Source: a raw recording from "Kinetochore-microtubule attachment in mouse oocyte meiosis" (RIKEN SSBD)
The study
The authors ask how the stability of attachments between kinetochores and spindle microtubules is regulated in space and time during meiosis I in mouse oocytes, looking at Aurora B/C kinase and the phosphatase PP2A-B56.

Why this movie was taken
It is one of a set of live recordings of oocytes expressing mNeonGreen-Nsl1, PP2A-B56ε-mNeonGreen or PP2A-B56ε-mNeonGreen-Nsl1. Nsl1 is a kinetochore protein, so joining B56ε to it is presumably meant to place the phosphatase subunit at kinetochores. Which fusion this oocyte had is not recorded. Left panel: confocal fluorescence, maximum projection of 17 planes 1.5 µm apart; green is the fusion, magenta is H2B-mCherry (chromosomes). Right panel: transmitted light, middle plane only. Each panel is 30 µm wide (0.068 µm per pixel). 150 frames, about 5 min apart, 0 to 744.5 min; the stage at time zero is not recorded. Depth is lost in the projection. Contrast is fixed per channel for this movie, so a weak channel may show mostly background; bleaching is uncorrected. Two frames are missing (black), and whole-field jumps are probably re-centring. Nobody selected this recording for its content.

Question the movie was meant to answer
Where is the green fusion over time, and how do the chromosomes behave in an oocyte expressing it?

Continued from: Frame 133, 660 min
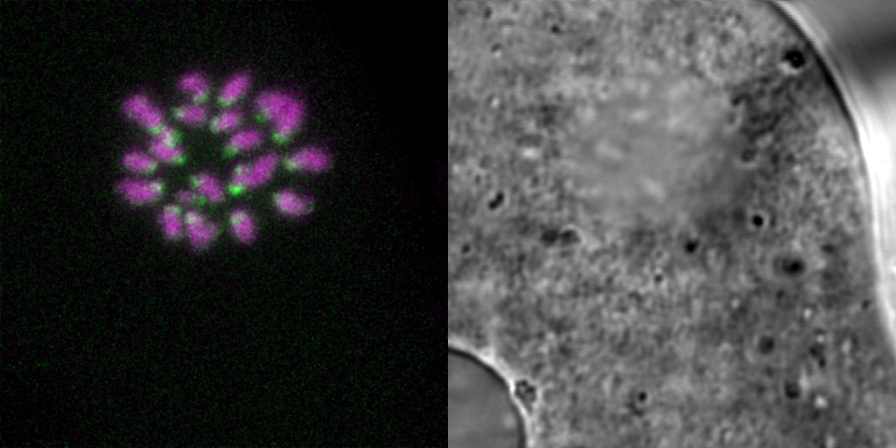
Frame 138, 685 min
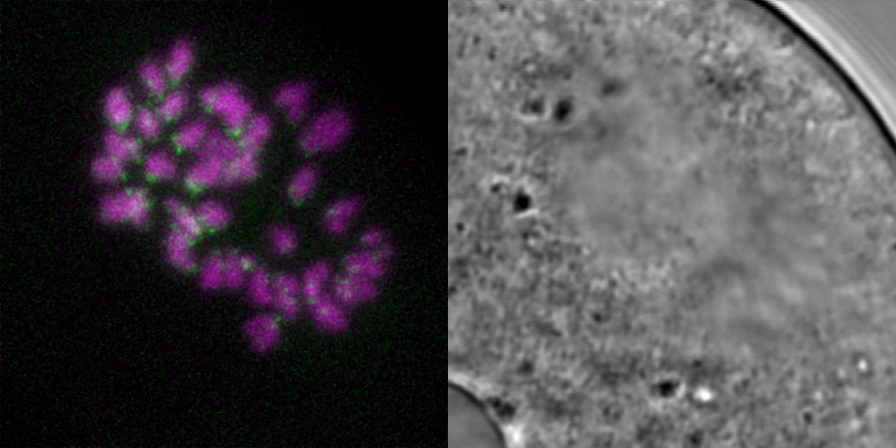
The oocyte is probably undoing its first division: the outer homologue set re-enters shared cytoplasm and joins the retained one. This is not anaphase II, because the inner rosette keeps about 20 bodies while more H2B-mCherry chromosomes arrive from beyond the field, first clearly at 670 min. At 670 min no membrane separates the rosette from the cytoplasm beyond; by 680 min a second organelle-poor zone adjoins the first with no visible boundary. Late furrow regression therefore looks likely, although a polar body overlying the oocyte could mimic some of this in projection.

The incoming set closes on the rosette by roughly 2–3 µm per 5 min and by 685 min its chromosomes border a shared hollow with the distorted rosette. Two spindles may be fusing, pulled together by interacting microtubules, but these are unlabelled. Fusion foci are weaker on the incoming set, which could mean less fusion there or greater depth. Together there are about 35 resolvable bodies, as expected if both sets are retained and some overlap.

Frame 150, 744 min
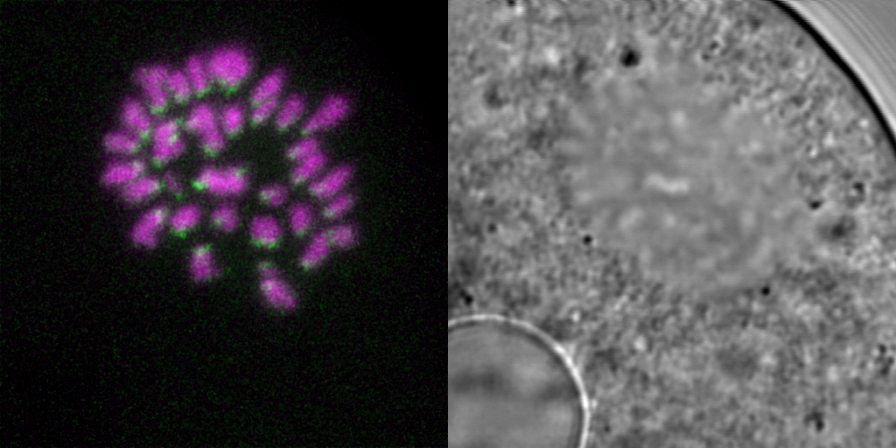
The oocyte is merging both homologue sets into one shared array, probably on a single meiosis II spindle, supporting late failure of cytokinesis. The two organelle-poor zones become one by 695 min, with no membrane across it, while H2B-mCherry chromosomes surround a hollow about 8 µm wide. Merging is then slower: the ring rounds up, and from 725 min chromosomes along its lower side move into the hollow, leaving a compact array about 17 µm wide.

Most fusion foci face inward while arms radiate outward, including on the formerly outer set, as expected if one central microtubule mass now engages both sets. Biorientation remains unproven, and there is no anaphase II. I count roughly 32–36 bodies, compatible with about 40 chromosomes once overlap is allowed for, so the egg is probably diploid. A small body with its own foci persists from 695 min, possibly a separated chromatid.

The smooth, granule-free round body about 11 µm across at the edge of the field is not part of this change: it has sat in the cytoplasm since well before the first division, and is probably an inert inclusion such as a droplet left by injection, or a vacuole.

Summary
The oocyte resumes meiosis I: its nuclear envelope opens between 30 and 40 min and H2B-mCherry chromatin condenses. From 75 to 165 min bivalents separate and spread over a hollow shell, with many kinetochore foci facing inward, probably around a central microtubule mass (microtubules are unlabelled). Kinetochores then appear to exchange unsettled attachments for opposed ones: by 250–305 min most of about 20 bivalents carry foci at opposite ends, while three peripheral ones do not. Homologues begin separating at 360–365 min. By 385 min a furrow lies between the two sets and the fusion has gathered on the midzone, probably on antiparallel microtubules. That band narrows from about 13 to 5.5 µm by 425 min and then no further. The retained chromosomes re-form an array by 535–565 min without a nucleus reforming, as expected on entry into meiosis II. The border with the outer compartment disappears from the imaged plane between about 605 and 620 min, and at 670–695 min the outer set returns and joins the inner one, so the first division probably failed late. The egg ends with one shared array, probably near-diploid, and no anaphase II.

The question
Partly answered. The fusion is at centromere-like foci before envelope breakdown (0–30 min), at kinetochores and faintly at two pole-like patches through prometaphase (to 305 min), strongly at the midzone in anaphase (380–460 min), and again mainly at kinetochores in the second array (565–744 min). Kinetochore foci dim abruptly as anaphase starts. Most bivalents appear to biorient over about four hours, but three seem unattached to opposite poles up to 360 min, and anaphase starts anyway. Midzone signal favours a B56ε-containing fusion without proving it: PP2A-B56 acts there in other cells (PMC7108865). One other oocyte of the set shows equally strong midbody signal, while another, with bright kinetochore foci, shows only a small spot, though its anaphase is sparsely sampled. With every construct unrecorded, no identified control and no microtubule label, one oocyte cannot show whether the fusion altered attachment stability or caused the failed division. Spindle tilt hides final plate alignment and segregation accuracy.

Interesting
1. The two homologue sets reunite about five hours after furrowing. The midzone band stays about 5–6 µm wide, so the intercellular connection may never have sealed. I am fairly confident the sets merge, less so of the cause: another oocyte of the set keeps a large polar body despite a similarly wide midbody, so width alone is not enough. Illumination damage could contribute. Test: whole-cell membrane and tubulin imaging across constructs and imaging doses, then a chromosome count.

2. Anaphase starts with two rounded bivalents and a V-shaped one still holding inward-facing foci. The checkpoint responds weakly to a few such chromosomes in mouse oocytes (PMC3898714), or tethered phosphatase may silence it early. Moderate confidence, since tilt obscures depth. Test: Mad2 imaging and cold-stable microtubule assays, comparing Nsl1 alone with phosphatase-binding-deficient B56ε.

3. On merging, chromosomes from both sets form one ring with foci inward within about 25 min, suggesting that two spindles can fuse by microtubule interaction and share their chromosomes. Moderate confidence in fusion, low in mechanism. Test: tubulin and pole markers during merging, with Eg5 or dynein inhibited.

